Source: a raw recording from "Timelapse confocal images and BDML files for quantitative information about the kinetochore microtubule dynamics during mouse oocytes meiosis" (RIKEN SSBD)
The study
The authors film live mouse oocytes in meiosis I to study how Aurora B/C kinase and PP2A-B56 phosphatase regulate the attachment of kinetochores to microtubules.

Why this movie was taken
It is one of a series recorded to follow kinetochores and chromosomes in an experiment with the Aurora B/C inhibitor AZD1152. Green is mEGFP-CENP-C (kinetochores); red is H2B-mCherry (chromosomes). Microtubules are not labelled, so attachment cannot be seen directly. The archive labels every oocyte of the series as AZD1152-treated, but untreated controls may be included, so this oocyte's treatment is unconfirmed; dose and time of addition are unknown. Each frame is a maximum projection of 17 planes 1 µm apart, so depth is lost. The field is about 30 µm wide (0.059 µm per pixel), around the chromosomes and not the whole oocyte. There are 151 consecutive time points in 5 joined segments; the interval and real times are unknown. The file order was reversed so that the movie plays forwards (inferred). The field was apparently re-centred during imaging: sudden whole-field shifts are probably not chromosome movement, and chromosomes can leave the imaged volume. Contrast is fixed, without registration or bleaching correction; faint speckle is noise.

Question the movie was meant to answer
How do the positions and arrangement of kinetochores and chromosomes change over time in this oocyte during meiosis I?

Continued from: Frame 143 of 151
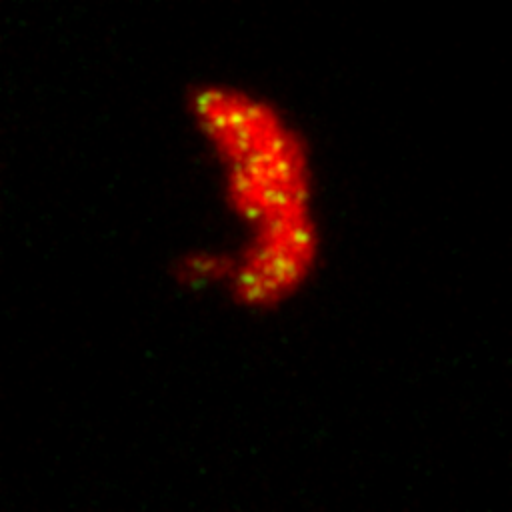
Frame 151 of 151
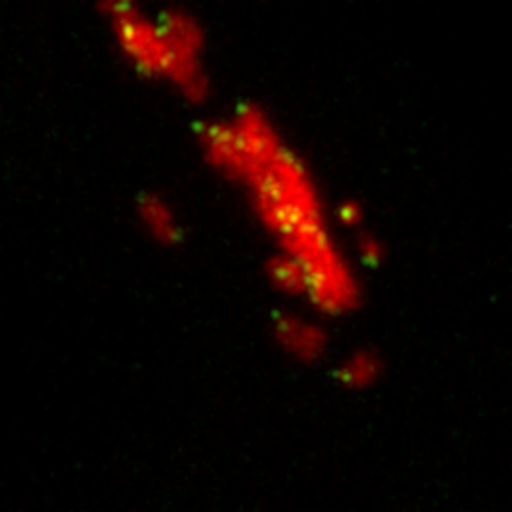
The oocyte is stretching its chromatin out again and breaking it into unequal pieces, instead of rebuilding two compact sets. The arc straightened into a rod by frame 146 and lengthened from about 13 to at least 21 µm by frame 148. A constriction appeared near one end by frames 149 to 150 and a gap of 1 to 2 µm had opened by frame 151: a piece about 8 µm long lies at the field edge, and small bodies flank the remaining 13 µm mass. A remaining or re-forming microtubule array is probably pulling it apart, although a sheet turning edge-on could add to the straightening.

The protruding lobe became two bodies with CENP-C foci facing each other and arms outward. Their centres moved from about 3 to nearly 6 µm apart by frame 148, so they moved arms first, which fits arm pushing or plasma flow better than kinetochore pulling. This did not last: they were about 4 µm apart at frame 149, overlapped as one body at frame 150, and now appear as one body with foci about 3 µm apart at its opposite ends. They may have come together and passed each other, or their line may have tilted into depth.

Two lower bodies carry close foci at one end, like separated homologues with paired sisters. The movie ends with condensed chromosomes and no clean segregation.

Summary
In meiosis I, kinetochores of each bivalent must be pulled toward opposite poles; Aurora B/C releases wrong attachments and PP2A-B56 lets attachments stabilise. This oocyte began with diffuse chromatin and about ten centromere clusters (frame 1), compacted abruptly between frames 7 and 8, and dispersed its centromeres by frame 20. Bivalents formed an open ring (frame 31), then stretched and pivoted toward a shared axis, with all 20 resolved by frame 57. Over frames 57 to 110, many shuttled several micrometres along that axis with little change in kinetochore spacing, suggesting continuing attachment under shifting net force. Partial files at frames 87 and 94 to 95 dispersed, and no stable plate formed. From about frames 117 to 119 chromatin was drawn out, probably in anaphase I, with five outliers still unaligned. Two masses spanned about 22 µm end to end at frame 133, drew back into a 13 µm arc by frame 136, then stretched and split unequally by frame 151.

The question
The movie answers this partly. It clearly shows arrangement changing from clustered centromeres (frame 1) to an open ring (31), end-to-end kinetochores on a shared axis (54 to 57), prolonged shuttling without a plate (57 to 110), and disordered, partly reversed separation (117 to 151). Three other oocytes of the same series, whose treatment is equally unconfirmed, each gathered a compact plate; two then parted cleanly, about 160 frames after their chromatin compacted, against about 110 here, and the third was still undivided when its record ended. If the frame interval is the same, this oocyte entered anaphase early as well as unaligned. It does not show attachments, poles or the equator. Projection hides depth, bivalents left the volume after about frame 83, and kinetochores could no longer be paired from frame 123, so late fates are uncertain. Without known treatment or times, the defects cannot be assigned to Aurora B/C inhibition, although failed congression, a weak checkpoint and a retracted division would fit it [PMC3937256].

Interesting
1. Most bivalents aligned their kinetochores yet ran up to about 8 µm along the axis (frames 57 to 103). Orientation may be separable from congression, perhaps through weak antipoleward force or unstable attachment. The movement is clear; the cause is uncertain. Test: image microtubules in 3D, with cold-stability assays and chromokinesin perturbation.

2. The most distant bivalent kept both foci facing inward, about 0.7 to 0.9 µm apart, from frame 71 to 95. Both kinetochores may be attached to one pole, or only laterally. The orientation is fairly sure, the attachment a guess. Test: label poles and microtubules, and restore Aurora B/C activity by inhibitor washout.

3. The chromatin lengthened, shortened and lengthened again (frames 123 to 151). Uncut arm cohesin or chromatin bridges could recoil, a polar body could have been retracted, or the spindle could collapse and re-form. Confidence is moderate, since depth tilt contributes. Test: a separase sensor, REC8 staining, spindle and membrane labels, and laser cutting of the connecting strand.

